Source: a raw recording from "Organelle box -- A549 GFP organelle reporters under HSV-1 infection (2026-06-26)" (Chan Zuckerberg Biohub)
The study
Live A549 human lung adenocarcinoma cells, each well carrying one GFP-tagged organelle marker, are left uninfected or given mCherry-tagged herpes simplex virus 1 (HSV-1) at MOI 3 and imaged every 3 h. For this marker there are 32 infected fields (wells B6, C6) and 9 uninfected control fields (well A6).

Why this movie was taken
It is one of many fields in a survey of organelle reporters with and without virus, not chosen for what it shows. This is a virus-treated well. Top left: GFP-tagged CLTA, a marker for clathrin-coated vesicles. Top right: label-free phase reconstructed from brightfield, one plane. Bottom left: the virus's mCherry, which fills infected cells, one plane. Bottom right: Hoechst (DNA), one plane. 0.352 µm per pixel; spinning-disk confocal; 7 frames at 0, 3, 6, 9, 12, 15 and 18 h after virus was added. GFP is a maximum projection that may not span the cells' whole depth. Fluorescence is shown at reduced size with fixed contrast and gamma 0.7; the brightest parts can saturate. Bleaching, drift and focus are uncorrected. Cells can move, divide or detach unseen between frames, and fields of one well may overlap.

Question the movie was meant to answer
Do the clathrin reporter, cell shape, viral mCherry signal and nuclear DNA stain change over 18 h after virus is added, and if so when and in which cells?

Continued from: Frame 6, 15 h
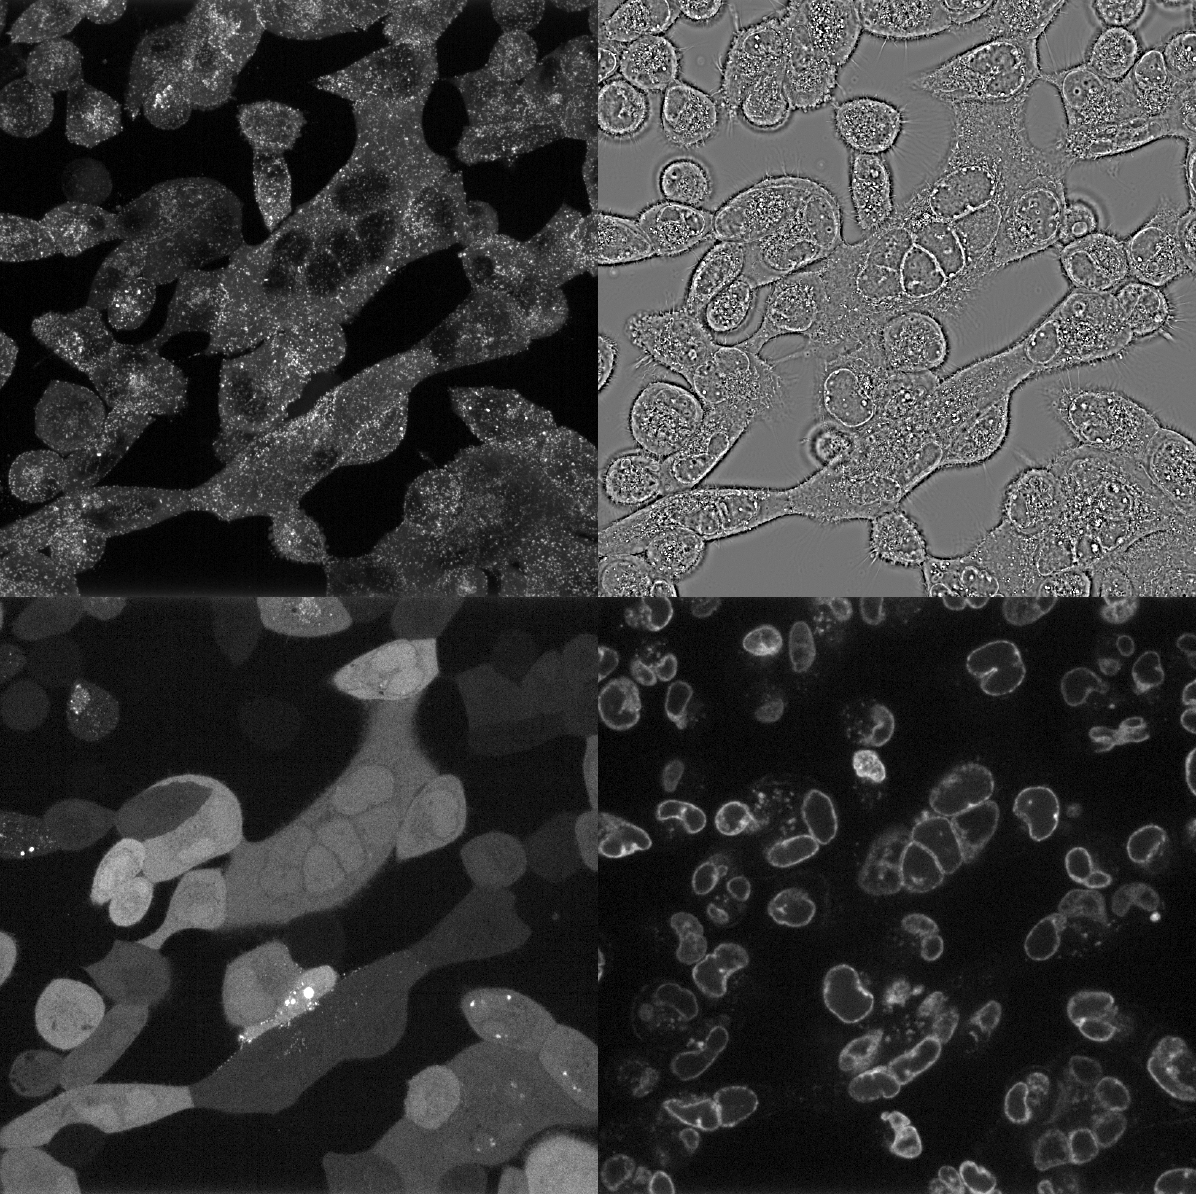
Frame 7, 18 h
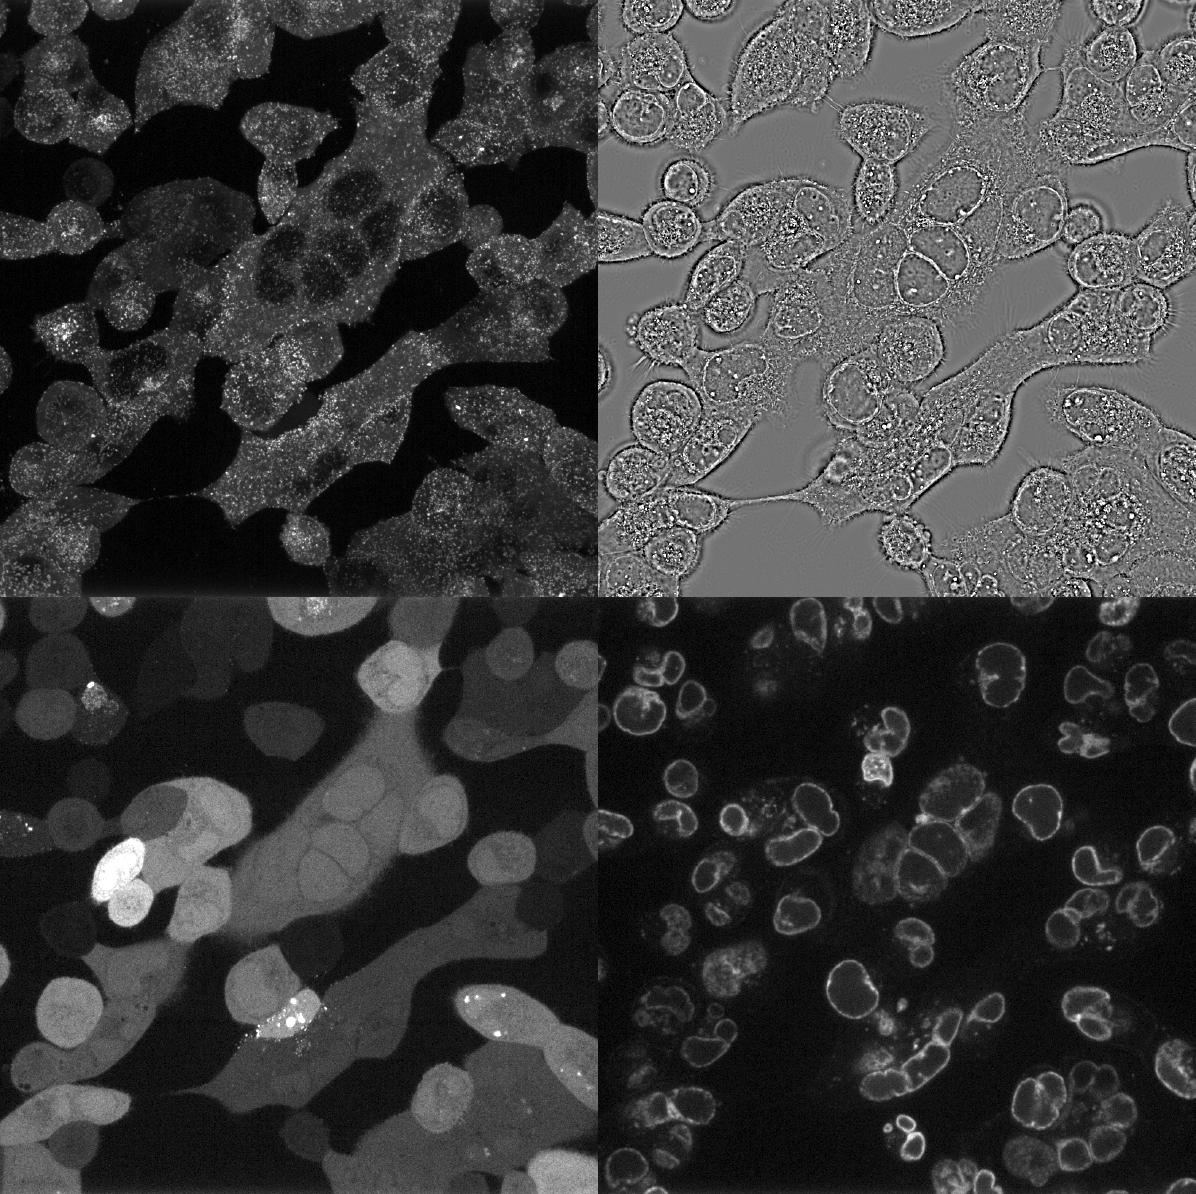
Cell fusion continues while viral gene expression keeps climbing. Near the left edge, neighbours that had distinct mCherry levels at 15 h, including a dim cell with dark spots, now share one nearly even level, consistent with their cytoplasms mixing. One member's dense CLTA cluster has given way to puncta around a dark nuclear shadow, as in the central syncytium, so fusion or flattening may disperse this clathrin pool. An adjacent mCherry-poor cell has rounded up with its cluster intact. The shared territory of the upper-right group has hardly brightened, whereas the cell along its lower side has roughly tripled its mCherry and now outshines it across a sharp border, so that pair has not fused.

One small cell beside the crescent-shaped cell has brightened to saturation, and the goblet-shaped cell is now clearly positive, so infected cells remain widely out of step. Nuclei in the central syncytium look larger and still rimmed, as continued replication-compartment growth would predict, although its mCherry has levelled off.

Retraction continues locally: the elongated syncytium has pulled away from the bright spindle-shaped body that fused by 15 h, leaving a thin tether. Most infected cells still remain attached and keep CLTA puncta.

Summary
HSV-1 delivers its genome to the nucleus, and the mCherry it encodes reports viral gene expression there. At 0 h the A549 cells formed a nearly closed sheet with CLTA puncta and juxtanuclear clusters, probably Golgi and endosomal coats. By 3 h margins were retracting, before any mCherry was detectable, and by 6 h gaps crossed by retraction fibres had opened; cell-free area reached about a third of the field by 12 h and then stopped growing. A few cells expressed mCherry at 6 h, many at 9 h, and levels rose unevenly to 18 h, so cells remained out of step. From 9 h, nuclei of mCherry-positive cells increasingly had dark interiors and thin DNA rims, consistent with replication compartments pushing host chromatin outward [PMC6832731]. Territories of even mCherry spanning several nuclei were present from 6 h, with further ones by 9, 12, 15 and 18 h, most simply explained by viral glycoprotein-driven fusion, although some cells were multinucleate before infection. CLTA puncta persisted throughout, while dense juxtanuclear clusters dispersed in some fused cells. Most infected cells were still attached at 18 h.

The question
Largely yes, with CLTA the exception. mCherry clearly changes: absent at 0 and 3 h, present in a few cells at 6 h, then spreading and brightening to 18 h. Cell shape changes earlier, from 3 h and strongly by 9 h, including in mCherry-negative cells. Three uninfected fields did the opposite: they stayed free of mCherry, closed their gaps and contained dividing cells. The retraction therefore belongs to the virus-treated wells, although the controls began less crowded and inoculum stress is not excluded. DNA rims mark most mCherry-positive nuclei from 9 h, and a fifth or more of mCherry-negative nuclei from 6 h, but a tenth or fewer of uninfected nuclei, so nuclear change may precede detectable mCherry. CLTA changes least securely: puncta density per cell area stays level and matches uninfected cells, and the slight dimming at 3 h occurs there too. Clusters disperse in some infected cells, whereas uninfected cells keep compact ones, but projection depth and flattening confound this.

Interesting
1. Fusion is selective. The central syncytium keeps sharp mCherry borders with adjoining infected cells through 18 h, and the reporter-negative wedge-shaped cell never gains CLTA from its neighbours, while a bright spindle-shaped cell and a dim neighbour merge between 12 and 15 h. Fusion competence may depend on surface glycoprotein level, receptor or contact area. Confidence in fusion is fairly high, in the cause low. Mixing two differently labelled cell populations, imaging every few minutes and blocking gD or gB would test this.

2. The juxtanuclear CLTA cluster disperses in the central syncytium by 12 h and in a left-edge cell that apparently fuses by 18 h, while an adjacent mCherry-poor, rounded cell keeps its cluster. Golgi fragmentation, known in other HSV-1-infected cells [PMC5572415], or the fusion itself could be responsible. Confidence is moderate to low, because flattening could mimic it. Full z-stacks with a trans-Golgi marker, with and without fusion inhibition, would separate these.

3. Bright mCherry puncta appear in the wedge-shaped cell by 9 h and later in a few others. That cell lacks the CLTA reporter, so its puncta cannot come from GFP-tagged clathrin. They could be lysosomal mCherry or aggregates. Confidence in the puncta is high, in their identity low. Co-imaging LAMP1 and an aggregate dye, plus correlative electron microscopy, would identify them.

